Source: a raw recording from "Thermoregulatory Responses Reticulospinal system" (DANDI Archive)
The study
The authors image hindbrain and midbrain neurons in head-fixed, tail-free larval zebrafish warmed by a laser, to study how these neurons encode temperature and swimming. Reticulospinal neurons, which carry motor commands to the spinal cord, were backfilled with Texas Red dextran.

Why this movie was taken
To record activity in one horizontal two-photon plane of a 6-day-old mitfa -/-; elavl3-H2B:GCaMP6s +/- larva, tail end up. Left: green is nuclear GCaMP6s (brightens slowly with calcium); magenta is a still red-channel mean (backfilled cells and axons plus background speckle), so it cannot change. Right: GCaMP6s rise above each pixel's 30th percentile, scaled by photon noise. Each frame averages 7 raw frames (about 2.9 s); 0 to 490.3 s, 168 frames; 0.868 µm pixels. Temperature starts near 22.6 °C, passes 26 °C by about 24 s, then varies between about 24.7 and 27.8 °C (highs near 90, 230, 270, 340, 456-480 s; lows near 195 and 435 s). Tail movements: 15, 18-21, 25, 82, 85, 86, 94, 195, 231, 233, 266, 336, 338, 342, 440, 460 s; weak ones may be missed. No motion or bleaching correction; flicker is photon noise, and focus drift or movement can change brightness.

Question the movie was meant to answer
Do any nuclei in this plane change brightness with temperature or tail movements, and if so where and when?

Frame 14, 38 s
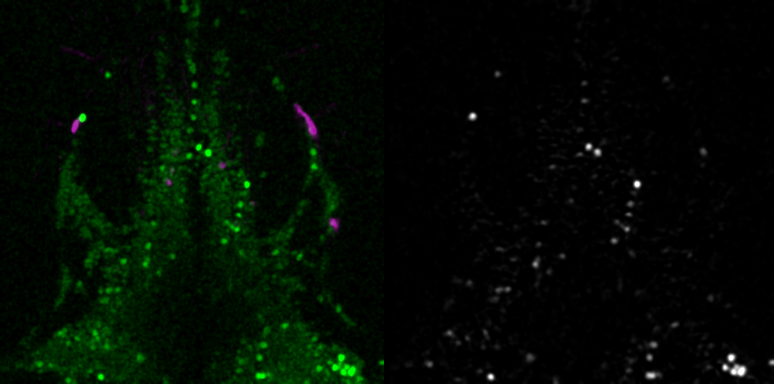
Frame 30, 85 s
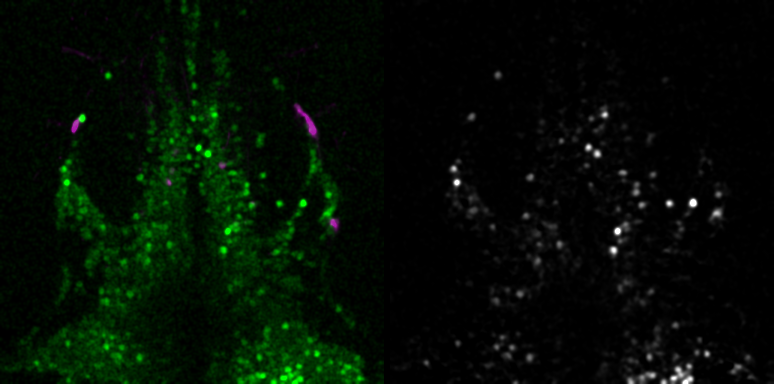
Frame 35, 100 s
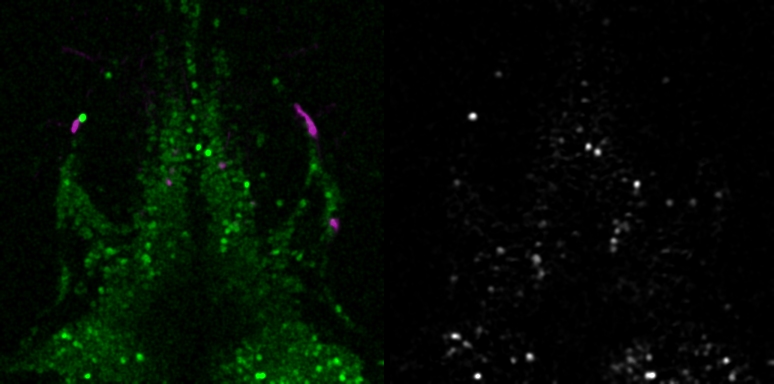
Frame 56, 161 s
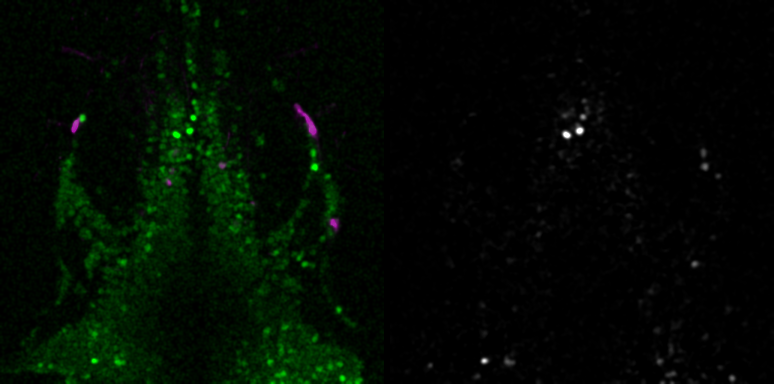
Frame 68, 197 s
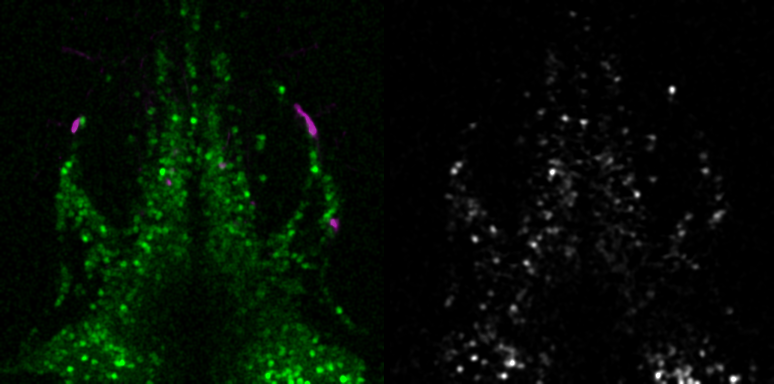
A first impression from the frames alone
Nuclei at the two lateral edges take turns, and the turns roughly follow temperature. Seen in the sampled frames: the nucleus beside backfill on the side opposite the strong medial row is bright at about 38-123 s, dim at 161-232 s, bright at 235-264 s and 320-349 s, and dim at 405 and 432 s. Its counterpart on the row side does nearly the reverse: raised at 153-223, 279-311 and 364-490 s, weak or absent at 235-264 and 320-349 s. The notes treat these cells separately and do not describe the reciprocity. Inference: one cell is brighter around the 90, 230-270 and 340 s highs and the other around the 195 and 435 s lows, so they could be a warm/cool-biased pair or left/right state cells. Against simple temperature coding, the row-side nucleus stays raised through the warm 456-480 s, and the other is not dark at 0 s, when the fish is coolest. An equally plausible cause is slow roll or depth drift of the head with laser heating, which would brighten one lateral edge and dim the other. That would matter for the whole dataset.

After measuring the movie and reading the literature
Two edge neurons alternate, but not with temperature
In one plane of one young zebrafish, two single cells on opposite edges of the hindbrain brighten in turn over tens of seconds, together with 34 of 327 other measured spots that lean by side, and the turns do not reliably follow temperature; small movements in depth could still contribute.

What is missing comes first. A red signal over time, neighbouring planes, tail direction and eye position would each test the cause, and none is available. The alternation is seen; its cause is inferred.

The observation holds for one pair in one fish. A nucleus on the left edge of the hindbrain and one on the right are bright in turn: r = -0.74, -0.71 after motion correction and -0.61 after removing image shift, beyond every shifted control. It holds in 109 quiet frames (-0.76) but fades to -0.20 in the last quarter. The cells have opposite signs in 7 of the 8 intervals examined.

Of the explanations offered, temperature fails: the difference follows it at 0.14-0.20, no better than shifted temperature, although 68 of 329 nuclei pass the same test. Simple tilt is unlikely: both signs occur on each edge, and green signal at backfilled material rises slightly on both sides. A left/right state gains partial support. Thirty-four of 327 other nuclei follow the pair, against at most ten under the null, and 25 of the 34 lie on the expected side (p 0.012; 0.051 away from the midline). Nine do not, and tilt would also predict a lean, so I do not call it a clean left/right signal.

Depth drift is the serious rival. It is real before 130 s, when the followers do not exceed chance (31 of 327, null up to 44) and agree poorly with later ones (r 0.20). Texture weakly predicts the difference throughout. After 130 s the evidence favours calcium: 51 of 327 nuclei follow (null up to 18), L and R change 1.88-fold and 0.63-fold in quiet frames while the median edge nucleus changes 3%, and reciprocity survives removal of components from 59 steady nuclei (-0.66).

Could processing have made it? Seven-frame averaging, smoothing and fixed contrast cannot create reciprocity, but clipping distorts L, and a single plane turns depth motion into brightness. Choosing two conspicuous cells also exaggerates an edge-to-edge story: cross-edge opposition is no commoner than same-edge in this movie, and is commoner in only 2 of 5 others. A swim reset is rejected, as only 4 of 8 bouts are positive.

The nearest work opened is the slowly alternating turning region (PMC10171858). What is left is a partly side-leaning case including isolated lateral nuclei, not found in the record. Interest is modest.

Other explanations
1. Depth drift (about 20% as main cause; a contributor before 130 s and at 197 s). For: L and R correlate with image shift at +0.51/-0.51; weak plane-wide texture coupling; 17.6% of nuclei change at least 1.5-fold between states over all quiet frames, 8.8% after 130 s. Against: survives shift and low-variance components; little texture change after 130 s. The sideways-shift calibration is not an axial one. The record lists 'Stable Z enabled', which may limit drift or step the focus.
2. Roll or tilt (about 8%). For: the followers lean by side (25 of 34), which tilt also predicts. Against: both signs on each edge, (68,163) and (309,125); edge tissue does not follow; green at backfilled material rises slightly on both sides, +4% left, +8% and +5% right. Clean red-channel test cannot be run.
3. Temperature-biased pair (about 4%). Against: no test beyond the null, with tuned cells in the same movie. A weak relation cannot be excluded from one 490 s run.
4. Left/right turning or eye-position state: a specific form of the best explanation, about 25% within it. For: side lean. Against: 9 of 34 on the wrong side; states of tens of seconds to over 100 s. Turn direction and gaze not recorded here.
5. Swim reset: rejected as a claim. The mean is p 0.02-0.03, but only 4 of 8 bouts are positive, and without 195 and 231 s p is 0.34. R alone falls, p 0.007, uncorrected.

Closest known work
PMC10171858 (opened, passages), the nearest: the zebrafish anterior hindbrain turning region alternates slowly left/right, faster when warmer. Same: slow opposed hindbrain activity. Differs: clean left/right populations, 13 fish, steady temperatures. Left as new here: only that two isolated lateral nuclei join a partly side-leaning opposed set under fluctuating warmth, in one fish.
PMC4841782 (opened, passages): same region and alternating turn chains. Differs: behaviour measured.
PMC6936144 (opened, passages): eye-position neurons in rhombomeres 5-8, some active persistently. Differs: gaze measured.
PMC7618495 (opened, passages): reticulospinal activity modules. Opposed pairs not described in the passages read.
PMC7318612 (opened, passages): depth motion of several microns makes false brightness changes; mouse synapses.
PMC12803470 (abstract only): three hidden states in the turning region.

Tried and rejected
- Temperature, its rate, and lags to 29 s: nothing beyond the null.
- My first statement that the groups are not split by side was wrong as worded: 25 of 34 lean to the expected side.
- Swim reset: rests on two events.
- Decay speed: not diagnostic. Sharpest next-frame ratio R1 0.06, L 0.29, other bright nuclei lower quartile 0.21.
- Width wider when bright (2.71 against 2.09 px for L): explained by saturation, not used.
- Cross-edge pairs as a special class: not more opposed than same-edge pairs in main (2.1% against 4.2% below -0.4) or in 3 of 5 others.
- For L, the counterpart is not unique: 7 of 327 other nuclei are more opposed to it than R1; for R1, L is the most opposed.
- Display processing: repeated frames none.

